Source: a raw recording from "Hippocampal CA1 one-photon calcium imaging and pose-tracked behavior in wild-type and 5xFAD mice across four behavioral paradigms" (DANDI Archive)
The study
The authors image dorsal CA1 in freely moving wild-type and 5xFAD (amyloid model of Alzheimer's disease) mice in open fields and a contextual fear task, some after saline or the NMDA-receptor blocker MK-801. The collection is for asking how CA1 cells represent place, movement, objects and context across days, genotypes and treatments.

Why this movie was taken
It is one routine session of many, day 2 of 3 in a round 98 cm arena. The mouse is a 12-month-old 5xFAD male given saline (control); the clip starts 256 s into the session, about 6 min after injection. Neurons express GCaMP6s (AAV, CAG promoter; brighter when calcium rises), seen one-photon through a GRIN lens. Left: fluorescence at fixed contrast. Right: local dF/F above each pixel's 30th percentile, diffuse background removed, black 0 to white +73.4%; field-wide changes show only on the left. 178 frames over 59.43 s, each averaging 10 raw frames (about 0.34 s); 2.53 µm per pixel. The source was motion-corrected and lossily compressed (blocky texture); it may be rotated or mirrored. Scored behaviour: by the wall 1.1-50.6 s, otherwise middle zone; motionless 21.6-23.3 s; rearing 28.2-28.8, 32.5-33.1, 38.0-39.5, 41.4-43.3, 45.9-46.5 s.

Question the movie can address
Which parts of the field change in calcium signal, when, and does this relate to the mouse's behaviour?

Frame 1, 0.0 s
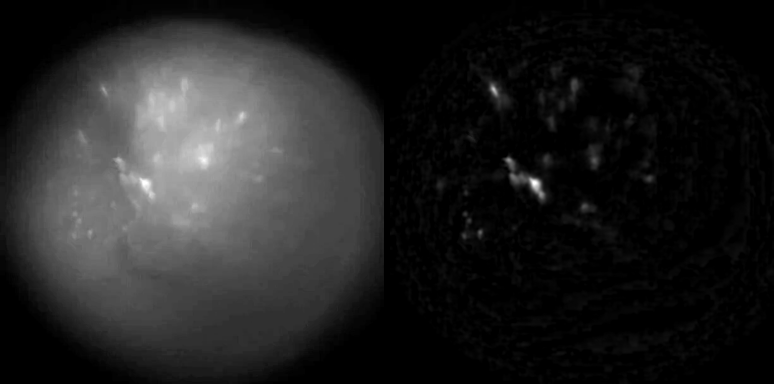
The tissue is dorsal CA1, where pyramidal cells combine entorhinal and CA3 input and fire in bursts, many of them when the animal occupies a particular place. Each burst lets calcium in through voltage-gated channels and NMDA receptors, and GCaMP6s brightens over a few hundred milliseconds, then fades over a second or more, so the signal is a smoothed record of spiking. This mouse carries the 5xFAD transgenes. In other work, amyloid models show both hyperactive and silent neurons, but one animal cannot show a genotype effect. The saline injection leaves NMDA receptors unblocked, and the test is whether particular cells become active with wall-running, stillness or rearing.

At the start the mouse is in the middle zone, about to reach the wall, and activity is sparse. An elongated chain of sources beside a dark line, probably a vessel, is well above its own baseline, as is a separate spindle-shaped source. The chain looks too long for one soma, so it is probably several neighbouring cells or somata with dendrites. Small puncta to one side and several faint patches are weakly raised. The broad glow elsewhere is mostly resting and out-of-focus fluorescence: many sources bright there are barely above baseline. One frame cannot say whether these signals are rising or decaying.

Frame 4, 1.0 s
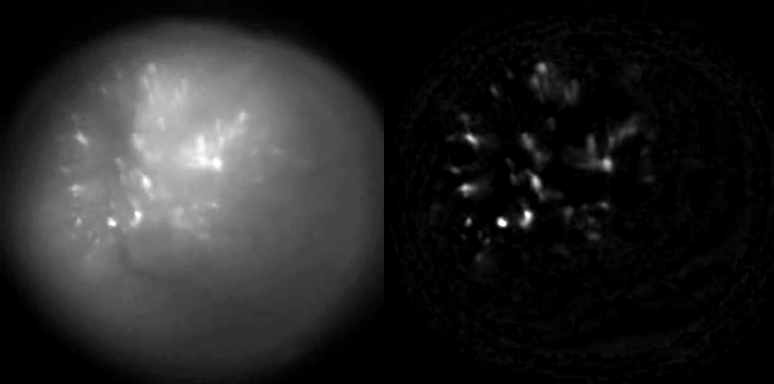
CA1 goes from a few fading cells to a broad, staggered recruitment just before the mouse is scored at the wall (1.1 s). The spindle-shaped source and the upper part of the chain dim through the interval, so their bursts were probably already ending at the start and calcium was being cleared. Meanwhile a compact source, probably one in-focus soma, appears near the vessel by 0.3 s and is intense by 0.7 s, as expected for a short high-rate burst. A source in the bright central region and patches beyond it follow by 0.7 s; by 1.0 s a curved source beside the vessel and several cells on its far side have joined.

The vessel and chain hold position while separate sources brighten at different times, which argues against tissue movement. The broad glow also rises, probably from out-of-focus cells and neuropil. Shared input as the mouse nears the wall could recruit these cells, but so could a spontaneous population burst; one approach cannot separate them.

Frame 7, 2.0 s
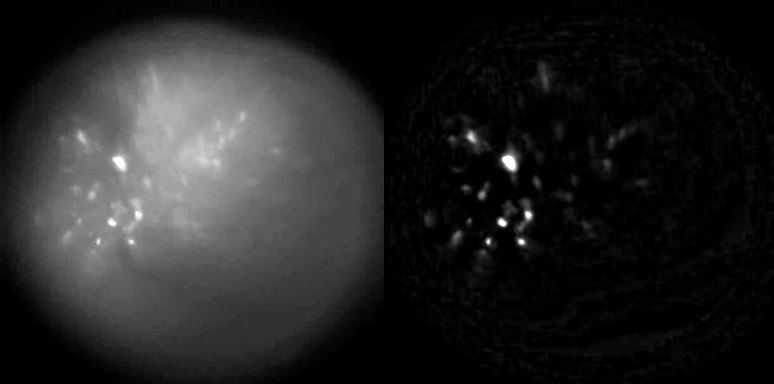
CA1's broad recruitment subsides and activity narrows to a few strongly firing cells, although the mouse has now reached the wall. The bright central sources and the field-wide glow fade from 1.3 s onward, so a shared drive probably lasted only briefly and calcium is now being pumped out. Their fall while the mouse stays at the wall argues against a simple "at the wall" signal, but fits either an approach-related volley or a spontaneous one.

Other cells join separately: a pair on the vessel's far side is bright by 1.3 s and then dims, and two compact sources near the vessel's lower bend follow by 1.7 s. Between 1.7 and 2.0 s one cell goes from near baseline to the brightest source in the field. So steep a rise suggests an intense burst, perhaps a complex spike or dendritic plateau, which calcium imaging cannot confirm. The compact soma by the vessel stays bright, from continued firing or slow GCaMP6s decay.

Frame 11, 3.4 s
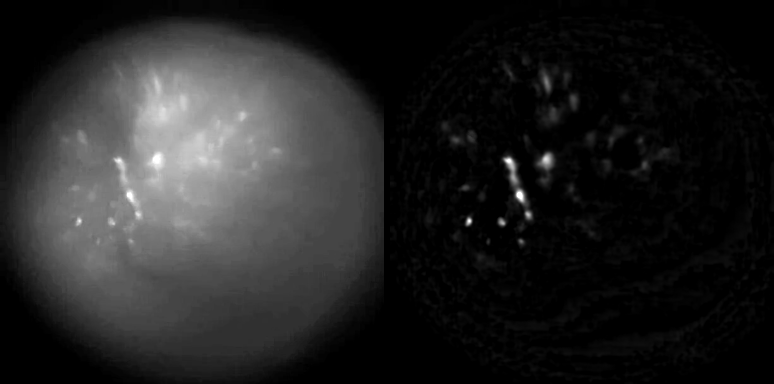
CA1 hands activity from one set of cells to another while the mouse stays at the wall. The cell that fired most intensely at 2.0 s fades steadily, as do the compact sources near the vessel's bend, consistent with calcium clearance and slow GCaMP6s decay after their bursts.

Between 2.7 and 3.0 s, the stretch between that cell and the curved source lights up, forming a nearly continuous line by 3.4 s. Only the upper end matches the chain seen at the start. The lower sources now follow a different line closer to the vessel, and the brightest source of the first frame is silent, so a different set of neighbours is active. The upper end fired about a second before the middle, which favours several neighbouring cells with overlapping processes, although delayed activation of a dendrite remains possible.

A central patch peaks near 2.7 s and fades, while a source across from the chain and streaks farther up the field brighten by 3.4 s; the central glow rises again too. Scored behaviour is unchanged, so wall contact alone cannot explain this turnover. Changing position along the wall could, as could internally generated activity.

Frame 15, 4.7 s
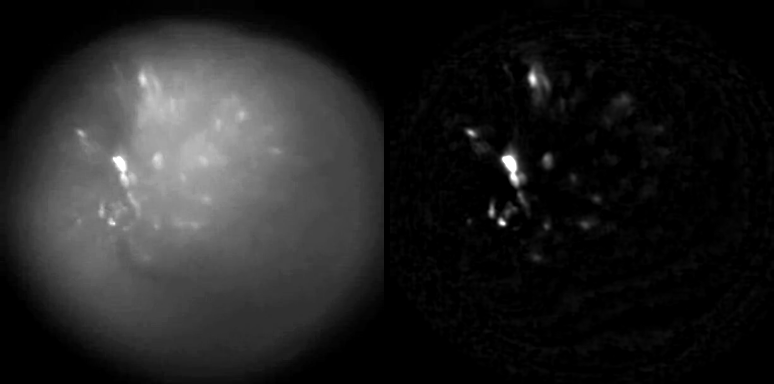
CA1 activity shifts along the chain as its upper end begins a new, stronger burst while its lower part falls silent. The upper source jumps between 3.7 and 4.0 s and stays intense through 4.7 s, with the adjoining segment brightening by 4.4 s, while the middle and lower sources fade. These opposite changes strengthen the case for several neighbouring cells and weaken the single-dendrite reading. The sustained brightness probably reflects repeated bursting, since one brief burst should already be decaying.

Near the vessel's bend, one compact cell reactivates by 3.7 s and an elongated neighbour joins by 4.0 s, as a more distant cell fades. A spindle-shaped source on the far side strengthens from 4.0 s, and streaked sources farther up the field ignite at 4.4 s. The central glow and the source across from the chain decline, so this is selective recruitment, not a field-wide surge. The mouse remains at the wall; a new position along it could drive these cells, but no position trace is available here.

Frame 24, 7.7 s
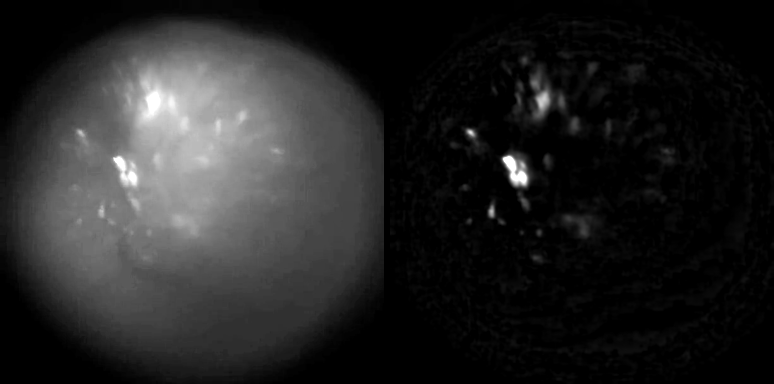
CA1 keeps one group of cells active along the chain while a second group ignites farther up the field. The chain's upper source has stayed intense since 4.0 s, too long for one burst's decay, so those cells are probably firing repeatedly. It exceeds the display range, which hides any separate bursts. A neighbour flanking the middle segment is clearly raised by 6.7 s and intense by 7.7 s; its separate timing and side-by-side position further support several cells here.

The earlier upper streak fades through 6.7 s, then a broader patch nearby flares by 7.4 s. Its size and soft edges suggest overlapping or out-of-focus cells. A diffuse lower-central patch rises at about the same time, and raw glow over the central field climbs by about 8%, as much as in the recruitment at 1.0 s, so this is a wide recruitment as well as a local burst and hints at shared input. Meanwhile, the compact cell at the vessel's bend falls silent and its elongated neighbour recovers after dimming.

The mouse stays at the wall. Place-field firing could explain the chain's persistence, as could an interneuron or abnormal hyperactivity; these frames cannot distinguish them.

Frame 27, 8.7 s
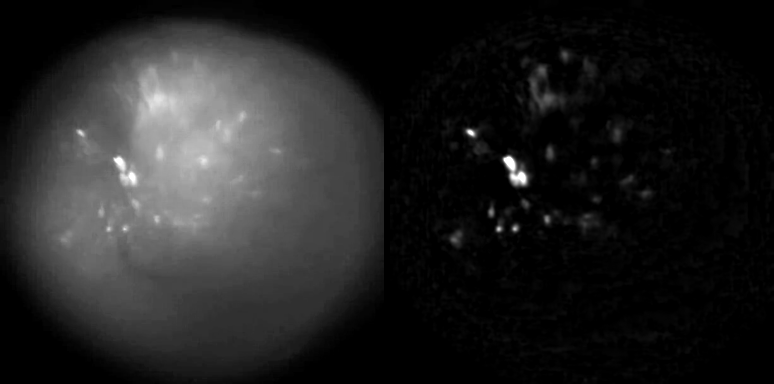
CA1 lets the upper-field burst die away while small groups of cells elsewhere take turns firing. The broad upper patch dims steadily from 7.7 s and leaves faint, separate streaks by 8.7 s. This roughly one-second fade fits calcium clearance and GCaMP6s decay after firing slows, and the remaining streaks support several overlapping sources. The diffuse lower-central patch lasts slightly longer, then weakens by 8.7 s, so any shared input did not hold the two regions together.

New recruitment is staggered: a compact cell beside the lower-central patch and a central source brighten by 8.1 s, and the source across from the chain follows by 8.4 s. Two compact cells near the vessel's bend then ignite together between 8.4 and 8.7 s, as a softer patch on the far side strengthens. Their near-synchrony suggests common input, though one coincidence is weak evidence. The chain and its flanking neighbour stay intense, probably through continued firing. With the mouse still at the wall, wall contact alone cannot explain this sequence.

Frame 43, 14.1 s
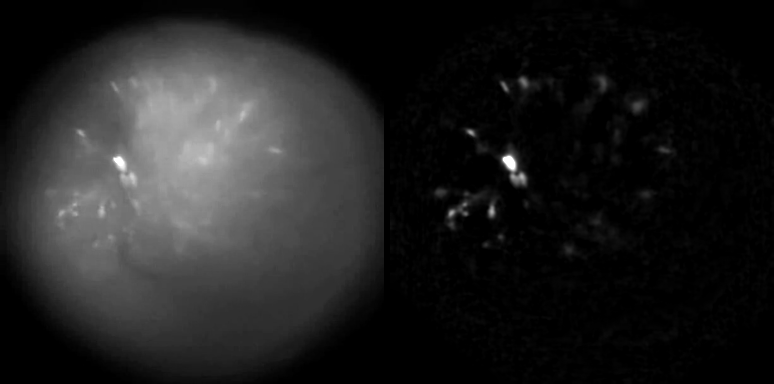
CA1 lets its most persistent cells fade in steps, then recruits some of them together with a new group by 14.1 s. Beside the vessel, the large upper cell of the chain and the side-by-side pair just below dim together to about 10.4 s, brighten again near 11 s, then fade once more. The shared second rise suggests another burst driven by common input. The final fade takes roughly a second and a half, as calcium clearance and GCaMP6s decay would, leaving the upper cell weakly raised at 13.1 s. By then one member of the pair has strengthened and outshines it. By 13.8 s the upper cell jumps back to intense and holds to 14.1 s while the pair dims, good evidence that they are separate neurons.

Meanwhile, compact cells near the vessel's bend take turns and fade, and a central source peaks around 12.4 s. By 13.8 s, the elongated neighbour and a cluster of puncta with thin links also light up on the far side. These could be several small cells or one neuron's beaded processes. Their coincidence with the upper cell suggests shared input, but with the mouse still at the wall and no scored transition, its trigger is unknown.

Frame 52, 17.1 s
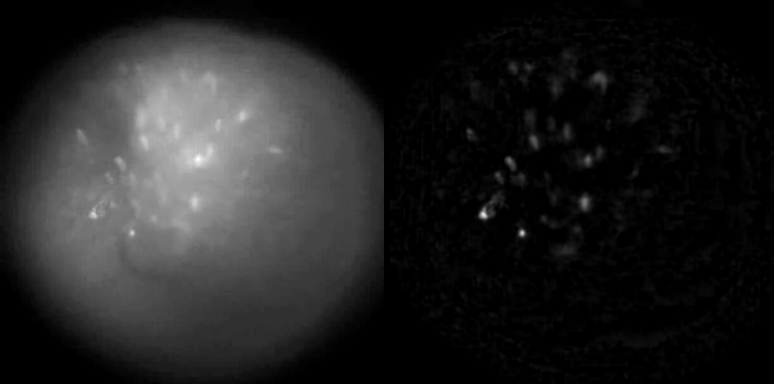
CA1 shifts from a few dominant cells to many moderately active ones, in another staggered recruitment. The chain's upper cell holds to 14.8 s, then fades to a weak signal by 17.1 s, as expected if firing stops and calcium is cleared. The pair below brightens again at 15.4 s and then weakens. The far-side puncta dim together by 15.4 s, which fits one neuron's processes or cells sharing input.

New sources appear beyond the vessel at 15.1 s, several join by 15.4 s, and activity is scattered widely by 16.1 s, when the far-side spindle also flares. Many then fade by 16.8 s, but the central glow stays raised, probably from out-of-focus cells and neuropil. At 17.1 s a loop-shaped source near the elongated neighbour and a compact cell at the vessel's bend ignite.

The spindle also fired in the recruitment at 1.0 s, but nearly all the other strong cells differ and the active area is little more than half as large, so this is not a replay of that event. The mouse is already at the wall, so arriving there is not required for broad recruitment. Changing position or an internally generated burst could drive it.

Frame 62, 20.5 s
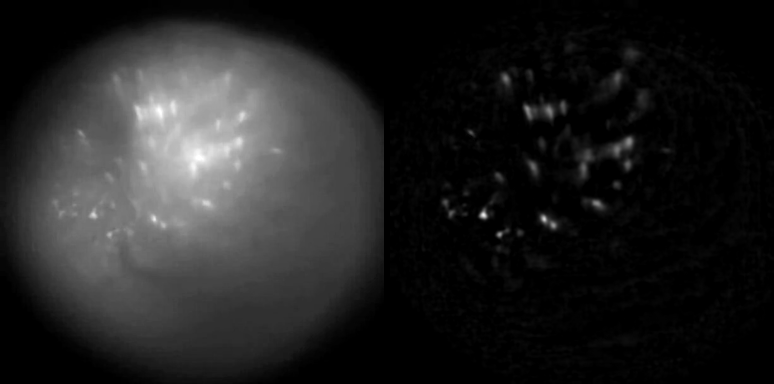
CA1 concentrates its firing in a tight group of neighbouring cells, then recruits the central field by 20.5 s. Between 17.1 and 17.8 s, several parallel, elongated sources ignite beside the upper vessel, probably somata with proximal dendrites. The strongest stays intense through 18.8 s, suggesting repeated firing, then weakens as a neighbour joins by 19.5 s. Unequal timing supports separate cells, though scattered light may exaggerate their synchrony. In other work, adjacent CA1 cells often have unrelated place fields, so shared transient input is one possible explanation.

On the vessel's far side, linked puncta rise together by 19.5 s and dim by 20.5 s, probably the set seen at 14.1 s. Their repeated co-activation strengthens the case for one neuron's processes or a commonly driven group.

A central band of sources and the raw glow then rise by 20.5 s. This begins before scored stillness at 21.6 s, so immobility cannot have triggered it; slowing down or internally generated activity might have.

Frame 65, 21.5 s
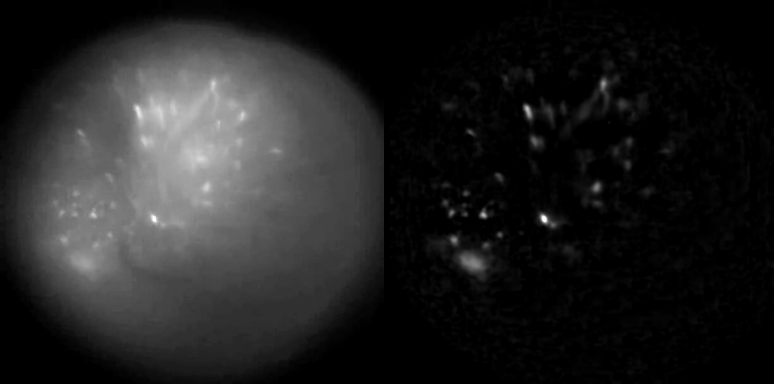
CA1's central recruitment dies away within about a second, leaving a few local groups active just before the mouse is scored motionless (21.6 s). The central band and raw glow fall steadily from 20.8 s, fitting the end of a brief shared drive followed by calcium clearance. Because the decline precedes scored stillness, slowing down could contribute, but so could the burst simply ending.

Other cells diverge. At the vessel's bend, one of two adjacent cells intensifies by 20.8 s and stays bright as its partner fades; in the upper vessel group, one cell likewise outlasts its neighbours. A streak farther up the field brightens and shows a forked outline by 21.5 s, possibly crossing or branching processes.

On the far side, a broad, soft patch emerges at 20.8 s and is strong by 21.2 s, with a compact neighbour. It is probably out-of-focus neurons; so fast a rise makes a slow astrocyte signal less likely. Nearby puncta change unequally, weakening the single-neuron reading.

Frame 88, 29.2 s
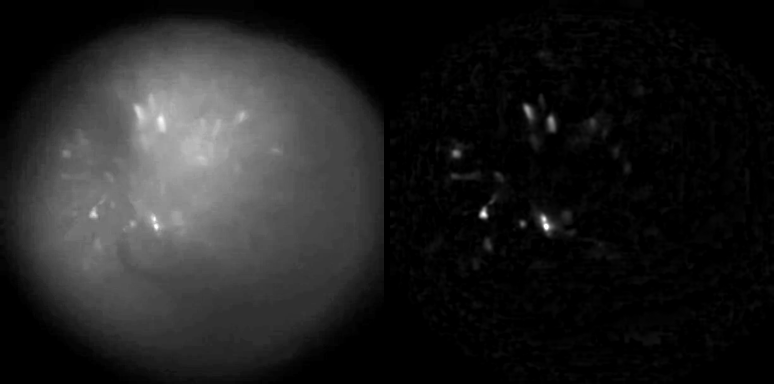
CA1 narrows its activity while the mouse is motionless (21.6-23.3 s), then recruits many cells after it moves again. The intense cell at the vessel's bend is nearly silent at 22.8 s, strong again by 24.2 s and still active at 29.2 s. That resembles a movement-linked cell, but it was already fading at 21.5 s and stayed mostly silent through the first 17 s of movement, so position or internal drive fits better. Stillness does not silence CA1: a large source beside the upper vessel and a compact far-side cell are bright at 22.8 s, and the chain's upper cell flickers weakly.

From 24.2 to 26.5 s the upper vessel group, a large cell just below it and central sources fire in staggered turns, and the raw glow rises, suggesting shared excitation across separate cells. The chain stays silent, so the recruitment is selective. Central activity is already weakening by 27.9 s, so the rear at 28.2-28.8 s cannot have started that decline. No broad recruitment is present at 29.2 s, although a neighbour of the intense bend cell has begun its own burst.

On the far side, one bright punctum repeatedly shows the same thin process, probably a soma with its dendrite. Its neighbours fade independently, which favours several cells there.

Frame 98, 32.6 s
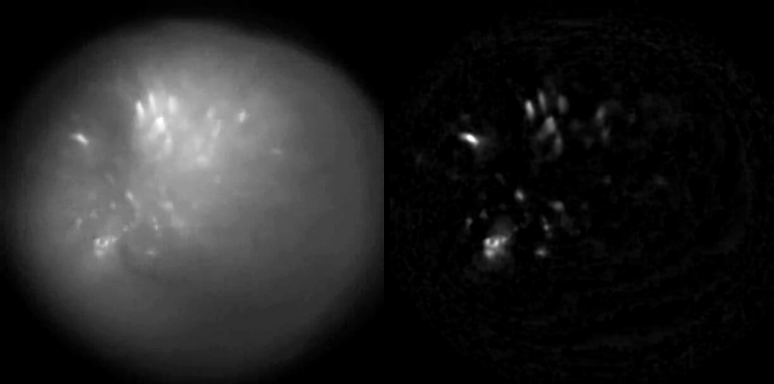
CA1 passes activity through three neighbours at the vessel's bend, then recruits a separate far-side group just before a rear. The cell that led the bend dims steadily and is weak by 30.2 s, with no scored stillness. The neighbour that joined it near 29 s stays intense to 29.9 s, brightens again at 31.2-31.6 s and is weak by 32.6 s. A third compact source just below appears at 29.9 s, peaks near 30.9 s and then declines, consistent with a burst followed by calcium clearance. Their offset timing supports separate neurons with partly shared input.

Beside the upper vessel, one cell joins its active neighbours by 29.9 s, as thin lines appear above and below the group. These are probably processes, although a slight tissue shift along the vessel edge could contribute.

By 31.9 s, the far-side spindle and a row of puncta begin to brighten; by 32.6 s the spindle is intense and the puncta form a dense, haloed cluster, while more upper cells and the raw glow rise. This starts before scored rearing (32.5 s), so preparation for the rear, position or internal drive could explain it, but not the rear itself.

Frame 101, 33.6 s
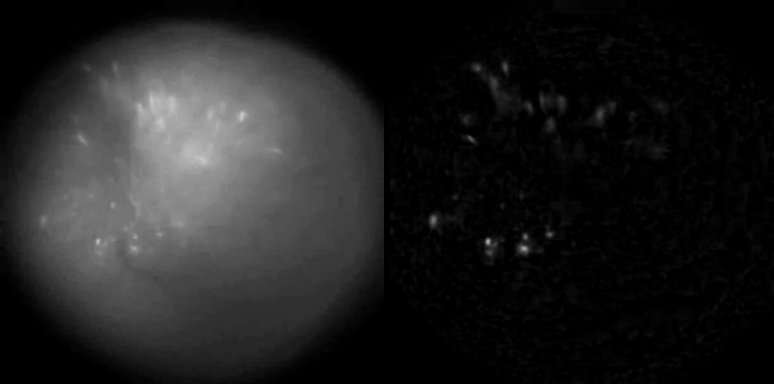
CA1 hands activity to new cells during and just after the rear (32.5-33.1 s). The far-side spindle and the upper vessel group weaken steadily from 32.6 s, as expected once bursts end and calcium is cleared. The haloed far-side cluster contracts to a ring of spots, and one spot outlasts the rest at 33.6 s, so it is probably several sources rather than one soma.

At the vessel's bend, two compact cells ignite by 32.9 s as a neighbour beside them fades. Both sets are visible together while the spindle holds position, so this is a handover, not tissue movement. A far-side edge cell brightens by 33.2 s, as does a broad streak beside the upper vessel, probably out-of-focus cells or processes.

The raw central glow falls along with most sharp sources, by about 5-8% from 32.6 to 33.6 s, so deeper cells and neuropil quieten too and the shared drive has probably ended. The few newly active cells outlast the rear, so they could signal its ending, a new position or internal drive.

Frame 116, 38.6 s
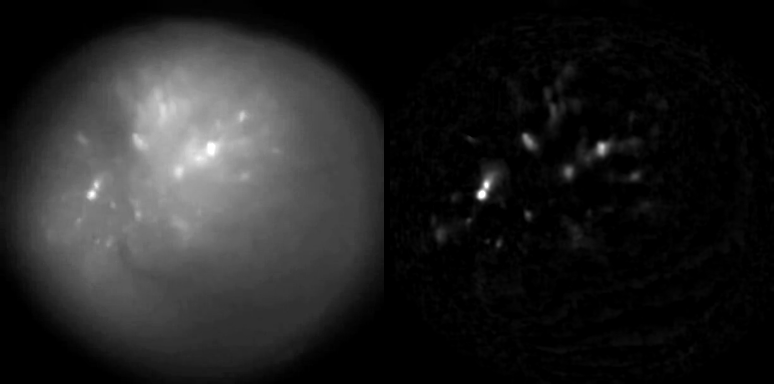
CA1 passes through a quiet spell, then recruits many cells at once around a new rear (38.0-39.5 s). By 34 s few cells are active, and the raw central glow sinks further by 35.3 s. A compact cell near the vessel bursts by 34.6 s. Its signal falls by half in about a second and a half, pauses near 36.6 s and is weak by 38 s, compatible with GCaMP6s decay plus a few further spikes. Two far-side cells follow by 36.9 s and weaken together.

The recruitment begins with the raw glow, which first rises in the frame spanning rear onset (37.9-38.3 s). Central sources and a vessel-side cell sharpen by 38.3 s, and two touching far-side sources become intense with a soft halo by 38.6 s, probably with scattered light or out-of-focus processes. Such a spread across separated sites suggests shared excitation, arriving at the rear rather than clearly before it. Similar recruitment came just before and into the 32.5 s rear but not the one at 28.2 s, so rearing is at most an inconsistent correlate; position could matter instead.

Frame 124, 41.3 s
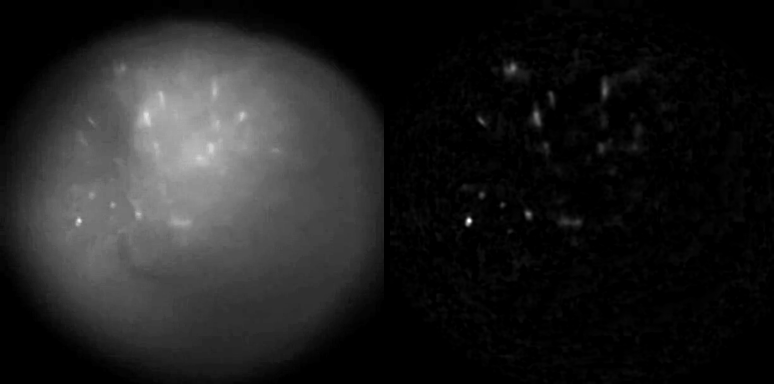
CA1 moves the recruitment on to the vessel's bend and upper vessel group, then lets it subside before the next scored rear (41.4 s). A compact bend cell and nearby puncta ignite by 38.9 s and the far-side spindle flares with them, while the touching far-side pair fades unequally, the lower member lasting longer; this fits two cells or a soma with its dendrite. Beside the upper vessel, one cell strengthens and an elongated neighbour joins by 40.0 s. By then the spindle has faded, and a separate slanted cell just above it brightens. The upper vessel cells stay strong at 40.3 s, after the rear ended (39.5 s), so the rearing posture is not needed to sustain them.

Most sharp sources weaken together by 41.0 s, falling by about two thirds in a second. That is an ordinary fade for cells in this recording, so a shared drive ending, followed by calcium clearance, is enough to explain it. Raw central glow is still slightly raised at 41.3 s, probably from deeper cells or neuropil. A new far-side cell and an upper-field streak appear by 41.0 s, before the next rear, so that rear cannot have triggered them.

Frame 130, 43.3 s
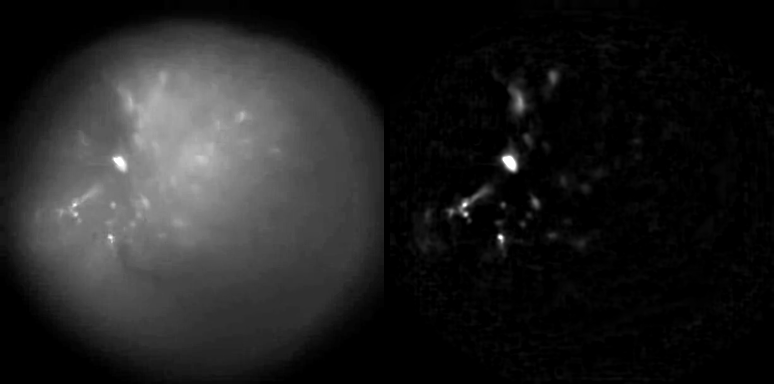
CA1 falls quiet as the rear begins (41.4-43.3 s), then recruits a new ensemble midway through it. Upper-vessel and upper-field sources fade by 42.0 s, apart from one cell that brightens briefly below the upper vessel group. The raw central glow ebbs, with only a brief upturn at 42.3 s, so rearing does not sustain the deeper central activity.

Between 42.0 and 42.3 s, a large compact cell by the vessel goes from baseline to the brightest source and stays intense to 43.3 s, suggesting a strong burst followed by further spikes. It occupies the same place as the chain's upper cell, which dominated the first 16 s, and it had been almost silent for over 20 s while the mouse stayed at the wall and reared three times. A far-side spot with a tapering process appears alongside it but builds slowly, showing fine side branches by 43.3 s. This is probably a soma with dendrites, and its different time course suggests a separate neuron sharing input. A bend cell and a broad upper-vessel patch follow by 43.0 s.

An older far-side cell holds position while dimming, arguing against sideways movement, though a focal shift could sharpen the switch. The delay after rear onset favours posture, position or internal drive over the act of rising.

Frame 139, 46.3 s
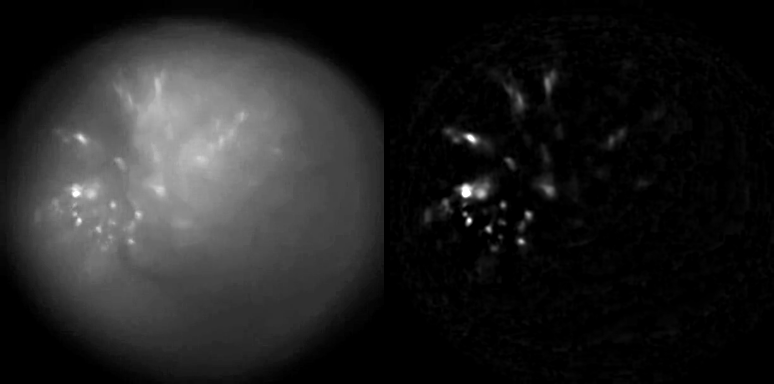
CA1 winds down the ensemble recruited during the last rear, then ignites a far-side group around the start of a new one (45.9-46.5 s). The chain's upper cell stays intense to 44.7 s, more than a second after that rear ended, then fades to a weak signal by 46.3 s, consistent with firing ending and calcium being cleared. So its activity did not require the rearing posture. The soma with the tapering process dims more gently. Neighbouring cells at the vessel's bend brighten unequally from 44.3 s.

The far-side spindle lights up at 45.7 s, close enough to rear onset that frame averaging blurs their order. By 46.3 s two touching haloed sources and many scattered puncta have joined, as the tapering process disappears. A focal shift could contribute to that swap, but the spindle's earlier rise supports real firing. The spindle also fired in the rears near 32.5 and 38.0 s. It fired at 1.3 and 15.8 s too, with no scored rear, and was silent at two other rears, so position along the wall or internal drive remains at least as likely as a link to rearing.

